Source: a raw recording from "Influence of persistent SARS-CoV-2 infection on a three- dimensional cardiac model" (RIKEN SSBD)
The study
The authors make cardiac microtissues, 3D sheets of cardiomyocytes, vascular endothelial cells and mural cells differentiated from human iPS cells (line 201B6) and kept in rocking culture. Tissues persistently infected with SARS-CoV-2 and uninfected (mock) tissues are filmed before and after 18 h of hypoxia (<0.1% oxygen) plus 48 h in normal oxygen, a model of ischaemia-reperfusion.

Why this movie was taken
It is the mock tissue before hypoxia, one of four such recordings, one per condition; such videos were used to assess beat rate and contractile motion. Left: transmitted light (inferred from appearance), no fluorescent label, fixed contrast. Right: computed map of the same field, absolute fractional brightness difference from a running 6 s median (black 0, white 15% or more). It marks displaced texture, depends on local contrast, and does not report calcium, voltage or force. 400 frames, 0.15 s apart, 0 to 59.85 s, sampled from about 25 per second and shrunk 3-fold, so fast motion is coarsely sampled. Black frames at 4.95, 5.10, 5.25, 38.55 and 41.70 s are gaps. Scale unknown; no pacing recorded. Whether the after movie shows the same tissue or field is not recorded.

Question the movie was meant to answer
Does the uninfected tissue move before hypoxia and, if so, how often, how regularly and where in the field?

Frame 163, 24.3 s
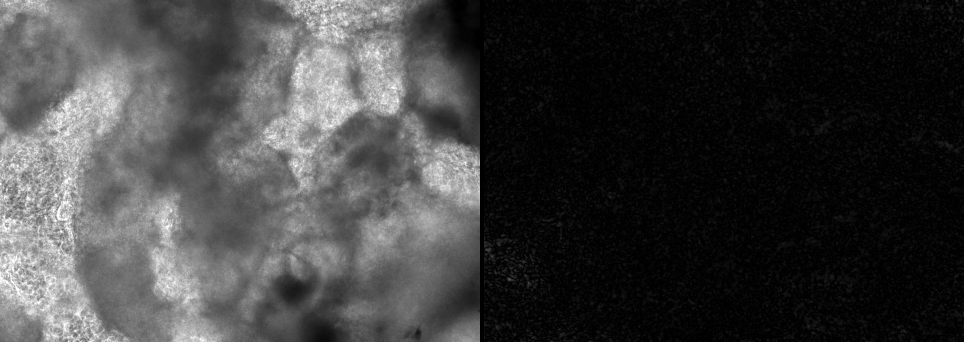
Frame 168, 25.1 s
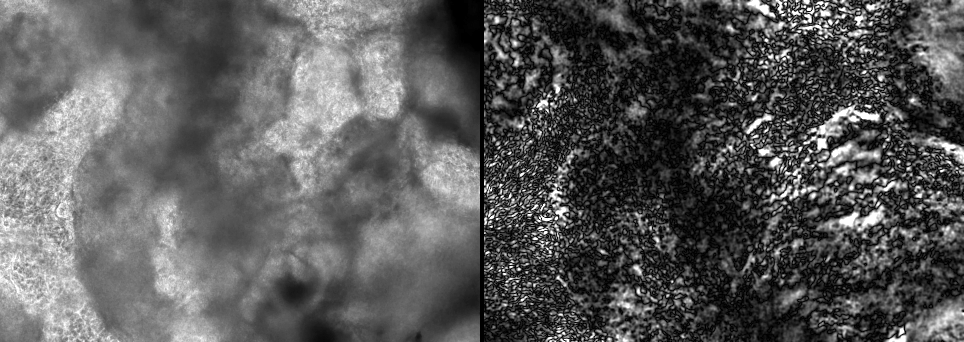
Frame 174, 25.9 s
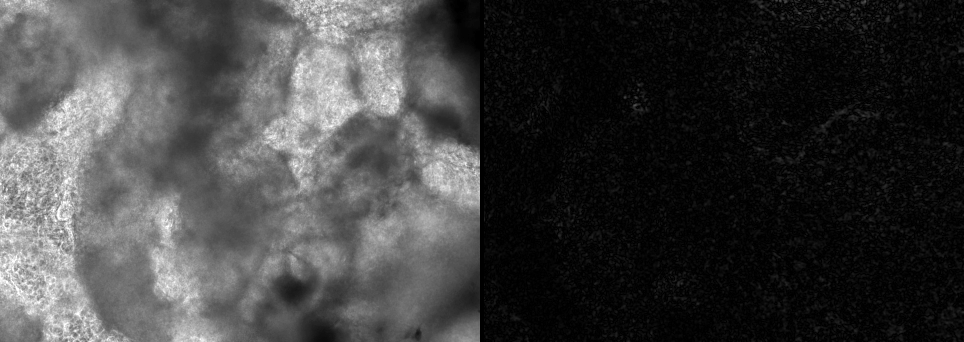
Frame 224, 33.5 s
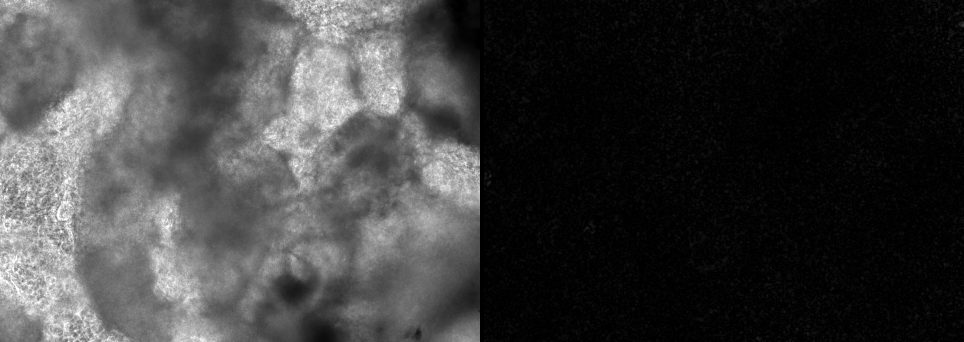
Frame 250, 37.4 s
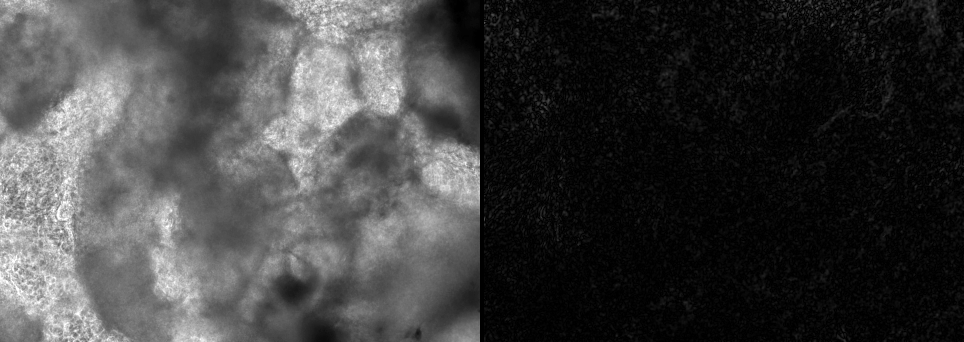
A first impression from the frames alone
A local contraction comes about half a second before two sheet-wide beats and is followed by the beat both times. Seen: the lower-left texture moves first at 24.3 s and 48.5 s while the right-hand lobe is nearly still. The whole sheet follows at about 24.9-25.05 s and 49.05 s. In the full-rate notes the corner and its neighbours converge, then the thin left tissue reverses as the main mass contracts. Known: half a second is long for conduction across well-coupled cardiomyocytes. Inference: three mechanisms fit. (a) A small excited patch may escape slowly into a large load (source-sink mismatch from thin to thick tissue). (b) A slow, local spontaneous calcium release may shorten the patch before it triggers a propagated action potential. (c) Local shortening may stretch its neighbours to threshold. The background does not predict any of these, and the sequence repeated with a similar delay.

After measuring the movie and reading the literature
Tissue corner twitches before some heartbeats, after others
In one recording of a lab-grown human heart tissue, one corner twitched about half a second before the rest of the visible field in two of five beats and 0.14 to 0.24 seconds after it in the other three; why is untested.

No voltage or calcium was recorded, and no cut or drug test is possible, so the mechanism proposed by the first reader cannot be tested here. What can be tested is the order of movement, and that holds.

The uninfected tissue beats five times in a minute. In 2 of 5 beats, thin tissue at the lower-left corner shortens about half a second before the right half of the field. The motion map shows it at frames 163-164 and 324-325. Grey-image tracking shows tissue converging within the field while the right lobe barely moves, and the two events have almost the same displacement field. Neither the running median nor coarse sampling could produce that.

The other three beats change the reading. Strain compared with strain gives corner lags of +0.14, -0.50, +0.16, -0.51 and +0.24 s in beats 1-5. The same local deformation appears at nearly the same size when the corner follows, and is almost absent from the field beat after a lead. Its width is 0.39-0.44 s in 5 of 5. No isolated corner twitch appears in 261 inter-beat frames. One measurement disagrees on the surface: low-threshold motion onset shows no corner lag in beats 1 and 3, since drag moves the corner before it shortens. Follow lags of about one frame are therefore less secure than the leads.

The best inference is an excitable patch, weakly connected, that can start or receive a beat. Faster entry than exit fits source-sink mismatch, but a different or longer route would also fit, because the origin differs between beats and the corner lies at the frame edge. A calcium release without an action potential is less likely, as the twitch looks alike in both roles. Stretch, or release from it, stays open: the right half starts as the corner relaxes.

It is not convincingly repeated in 0 of 3 other movies. In S3 before, 0 of 9 beats show such a lead. In S3 after, 3 of 12 beats have isolated early blocks I did not trace; in S2 after, 11 of 19 mapped beats have early upper-left blocks, which in 5 cycles examined are a field-wide graded shift.

Passages read in the source paper (PMC10829886) cover beat rate and pulsatile index, not regional timing. The nearest paper opened is PMC9541716: origin switching between beats. PMC7511828 warns that motion order need not be electrical order. What remains new is the length and reversal of one corner's lead, in one field, with two leads and three follows.

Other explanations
1. Long or winding conduction route outside the field or in depth: 0.15. For: the corner lies at the frame edge; the upper-left margin moves before the right. Against: centimetres needed at published speeds (scale unknown). 2. Local calcium release without an action potential, later triggering the field: 0.12. For: the patch shortens alone. Against: same pattern, amplitude and width as when it follows, and no second full twitch; not decisive without calcium or voltage. 3. Stretch, or release from it, excites the neighbours: 0.12, perhaps with weak coupling. For: the right half starts (24.90, 48.94 s) just as the corner reaches half relaxation (24.87, 48.98 s), and neighbours are displaced first. Against: displacement about 0.4 px or less; the upper-left starts while the corner is still short. 4. Two unconnected pacemakers meeting by chance: 0.03. Against: one corner twitch in each of 5 beats, equal leads, none isolated. 5. Different electromechanical delay without electrical delay: 0.02. Against: the sign reverses between beats. 6. Imaging or processing artefact, or passive drag: 0.01. Against: local convergence and a still right lobe in the grey image.

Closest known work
All opened at matched passages. Nearest: PMC9541716, murine cardiomyocyte cultures on electrode arrays. Same: spontaneous beats start at the edge and the origin switches, even between consecutive beats. Differs: about 29 cm/s in the example, no local contraction half a second ahead. What is left as new: the length (0.5 s) and reversal of a local mechanical lead in a human tissue. PMC6610482: human iPSC atrial-like sheet with narrow-to-wide isthmus; delay and block only at high pacing rates, ascribed to source-sink mismatch. PMC7511828: human iPSC sheets in which contraction starts at several sites and need not follow electrical order, a direct warning against reading motion as excitation; synchronous movement overall. PMC10154624: rabbit step delays, 20-89 ms atrium to AV node, 2-13 ms Purkinje to ventricle. PMC12477673: iPSC tissue in rabbit heart, intermittent coupling, 89±50 ms. PMC6864514: engineered pacemaker spheroids driving a monolayer; no comparable delay in the passages. PMC5339708: conduction speed; pacemaker site moves over days.

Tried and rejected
Could processing have made it? The 6 s running median could distort the motion map, but flow on the grey frames against a fixed pre-beat reference gives the same order. Sampling at 0.15 s and uneven source times can shift a lag by about a frame, not make a three-frame lead twice; it does limit the 0.14-0.16 s follow lags to about one frame. No identical neighbouring frames except black ones; gaps do not touch beats 2 or 4. The corner axis and the pattern used for projection were chosen from the led beats, so 12 alternative gauges and field-wide gauges were added.
Rejected or weakened: 0.25 px onset maps (neighbour drag, artefact patches); a first vertical gauge, diluted, in which beats 1 and 3 follow less clearly; corner strain against right-lobe displacement, replaced by strain against strain. Low-threshold motion-map onset does not show the follow lag in beats 1 and 3 (maximum lag 0.02 s), because the corner is dragged before it shortens; the follow result depends on strain. Total-displacement projection swings from -1.08 to +0.95 around beats and was not used for lag. Flow mapping of S3 after failed. The S2 after block lead was first taken as a possible repeat and is left unresolved. Preceding intervals (about 21 and 11.5 s before led beats; 12.6 and 8.6 s before others) show no rule.

